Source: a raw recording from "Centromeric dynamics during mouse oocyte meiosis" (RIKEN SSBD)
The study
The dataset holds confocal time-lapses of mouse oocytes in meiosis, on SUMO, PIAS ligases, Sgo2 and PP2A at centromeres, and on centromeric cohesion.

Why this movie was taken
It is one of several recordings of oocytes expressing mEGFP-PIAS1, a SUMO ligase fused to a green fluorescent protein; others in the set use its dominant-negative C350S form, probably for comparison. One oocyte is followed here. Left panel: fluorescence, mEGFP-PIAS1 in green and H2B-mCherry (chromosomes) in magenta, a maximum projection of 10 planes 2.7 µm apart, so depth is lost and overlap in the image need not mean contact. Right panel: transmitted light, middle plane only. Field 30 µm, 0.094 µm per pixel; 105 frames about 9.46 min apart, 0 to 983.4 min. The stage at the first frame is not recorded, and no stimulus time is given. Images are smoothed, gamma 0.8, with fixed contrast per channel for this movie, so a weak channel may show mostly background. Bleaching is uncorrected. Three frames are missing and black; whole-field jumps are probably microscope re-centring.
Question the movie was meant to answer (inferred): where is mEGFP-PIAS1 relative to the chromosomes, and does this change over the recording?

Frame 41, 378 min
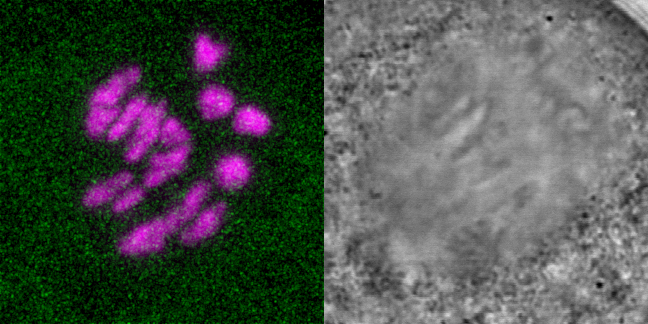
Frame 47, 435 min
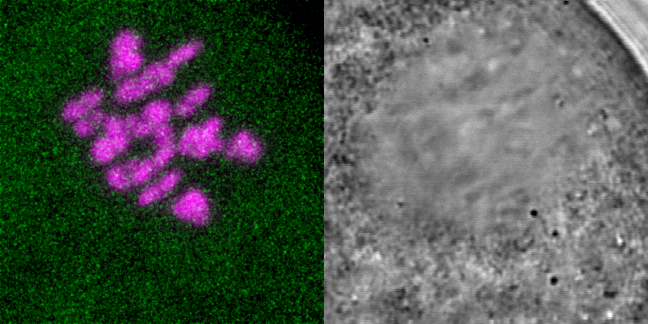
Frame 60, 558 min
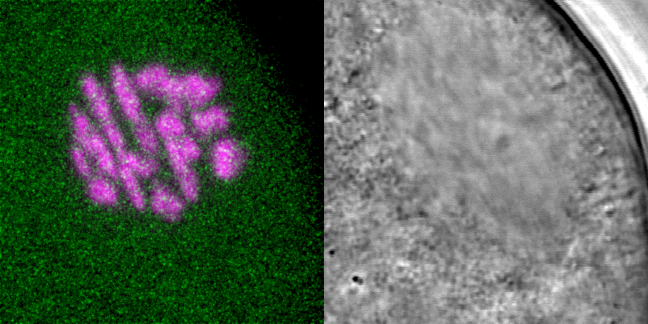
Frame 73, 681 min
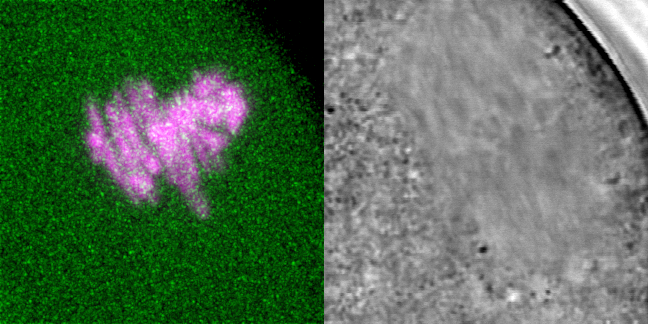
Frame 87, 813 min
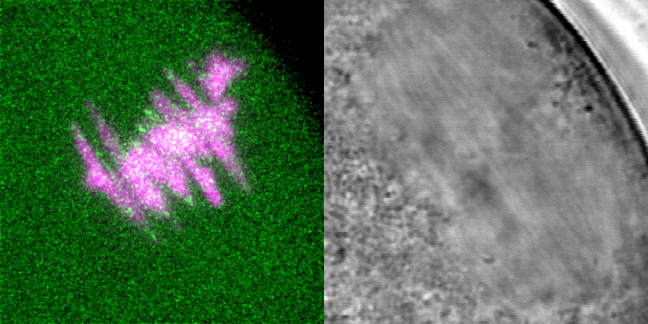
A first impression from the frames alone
MEGFP-PIAS1 reloads onto condensed chromosomes hours after nuclear breakdown, and loads faster than its pool grows. Seen: nuclear mEGFP-PIAS1 disperses by 38 min. A bivalent-shaped signal is recognisable only from about 454 min. The earlier notes put its ratio to adjacent cytoplasm at about 1.2 (378 min), 1.5-1.6 (about 500 min) and nearly 1.8 (740-830 min), while H2B-mCherry changes little over the onset. Known: a fixed-affinity unsaturated site would keep a roughly constant ratio as the pool refills. Inference: binding capacity or affinity may rise late in meiosis I, through phosphorylation, newly SUMOylated chromosomal proteins or self-reinforcing SUMO binding. The onset overlaps with bivalents turning end-on, but the excess stays after they lie in the image plane again, so viewing angle alone is a poor explanation. A fixed camera offset or autofluorescence could depress the early ratio.

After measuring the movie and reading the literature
PIAS1 builds up on chromosomes in meiosis I
In four of four mouse eggs examined, the SUMO ligase PIAS1 stayed faintly on the chromosomes after the nucleus opened and later brightened there relative to the cytoplasm, while a catalytic-site mutant was not detectably enriched on chromosomes in two of two eggs.

What cannot be tested comes first: no raw z-stack, mEGFP-only oocyte or FRAP is available, so a change of true affinity is not demonstrated, and nothing here tests cause.

When the germinal vesicle breaks down, mEGFP-PIAS1 that sat on chromatin is diluted into the cytoplasm, whose pool then refills over many hours. The first reader saw chromosomes light up only from about 454 min, loading faster than the pool grows. In this oocyte the cytoplasm brightened about 3-fold from 388 to 776 min while the chromosome excess rose about 7-fold. A background right beside the chromosomes leaves a smaller rise, about 1.27 to 1.65. But PIAS1 was not absent earlier: from 100 to 400 min the green pattern matched the chromosomes above a null in every usable frame of 4 of 4 wild-type oocytes. The apparent onset is an eye threshold.

These are maximum projections of very dim planes, and projection noise alone can make a fixed enrichment appear to rise. In eight of eight noise models the L10 enrichment still rose 1.4- to 2.4-fold after 300-400 min, and the same direction held in L14, L7 and L17. So projection contributes, but probably does not explain all of it.

Three measurements go against a simple rise. The ratio first falls and then climbs in L10 and L14, and corrected late values exceed those at 100-200 min by as little as 1.04- and 1.08-fold in some models. Isolated end-on bivalents in L7 give a flat ratio, though the mask-wide value rises. L10 declines again after about 830 min.

The catalytic-site mutant C350S showed no chromosome enrichment in 2 of 2 oocytes. A 30% excess injected into those frames was recovered, so the negative has force, and it argues against H2B leakage. It was compared mainly before about 450 min, because these oocytes divide while three of the wild-type ones do not.

My reading is that wild-type PIAS1 becomes more enriched on chromosomes during meiosis I and that its RING is needed for any enrichment. That chromosomal SUMO is the retaining mark, or feeds back on itself, is inference; aggregation of overexpressed protein and mutant misfolding remain open.

The nearest paper I opened is PMC5222697: in C. elegans oocytes the PIAS orthologue GEI-17 concentrates on the midbivalent after nuclear breakdown, and not without the SUMO E2. What remains is a mouse time course and the mutant comparison, and the latter is probably in the unread source, Ding et al. 2018 (cited), whose Fig S2C these files are named after.

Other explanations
1. Photon-limited maximum projection makes a fixed enrichment look as if it rises. It contributes; eight of eight model variants leave a rise from 300-400 min, but net rise over 100-200 min can be as low as 1.04 (L10) and 1.08 (L14). The models assume uniform background. Full explanation about 0.18. Raw z-stacks would settle it.
2. Spindle exclusion of the pool depresses mid-stage ratios. Seen in C350S, near/far-cytoplasm 0.62 at 420-480 min, which could help make the mid-stage low. A local background shrinks the effect but keeps it. Sole cause about 0.07.
3. Orientation, congression or overlap. L7 strengthens in images while bivalents are end-on and separate, but the isolated-bivalent ratio is flat there, and H2B brightens late in L10. Sole cause about 0.1.
4. H2B-mCherry leakage or camera offset. Leakage contradicted by 2 of 2 C350S oocytes; offset fitted in the model. About 0.03.
5. Self-association or aggregation of overexpressed protein: foci in L7 after about frame 70, very bright bodies late in L17. Not excluded for the late part, about 0.35, overlapping with the main reading.
6. C350S fails to bind through misfolding or a lost RING contact, not lost catalysis. Not excluded, about 0.35.

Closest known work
NEAREST, PMC5222697 (opened, passages read): C. elegans oocytes. The PIAS orthologue GEI-17 concentrates on the midbivalent after nuclear breakdown, and ubc-9(RNAi) abolishes its recruitment: 'SUMO conjugation is required for E3 ligase recruitment'. Same: a PIAS ligase loads onto meiotic bivalents after breakdown, depending on the SUMO pathway. Different: worm, ring complex, endogenous protein, E2 depletion, not a ligase mutant. Left as new, if the source does not already show it: a mouse time course of the ratio against a refilling pool, and C350S absence from chromosomes.

PMC4268692 (opened, passages read): C. elegans embryos. SUMO conjugates rise on metaphase chromosomes and fall in anaphase, needing UBC-9 and GEI-17. Different: mitosis, SUMO signal.

PMC9194678 (opened, passages read): mouse oocytes; PML gradually co-localises with SUMO during and after meiotic resumption. Different protein.

PMC11496499 (opened, passages read): SUMO-2/3 and Aurora-B by stage in mouse oocytes; no PIAS passage seen.

PMC1762334 (not opened, abstract): PIASgamma in human mitosis.

PMC3322456 (tried): not available.

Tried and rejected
- Reload from zero: rejected; correlation exceeds the null from 100 min on in 4 of 4 wild-type oocytes.
- Constant enrichment distorted by projection noise: not constant in any model. The size is model-dependent by several-fold, and some L7 fits approach the model's upper limit of 8, so no absolute value should be quoted.
- H2B leakage: rejected in 2 of 2 C350S oocytes.
- Isolated-bivalent measurement: went against the reading in L7 (flat) and is too sparse in L10.
- Absolute pools across movies: not comparable, since contrast is set per movie.
- Not used for the claim: L17 after division with bright bodies, L24 after 540 min (divides, then drifts to the cell edge).
- Not run: C350S L19 and L27 (five-movie limit); raw z-stacks, FRAP, mEGFP-only (not available).

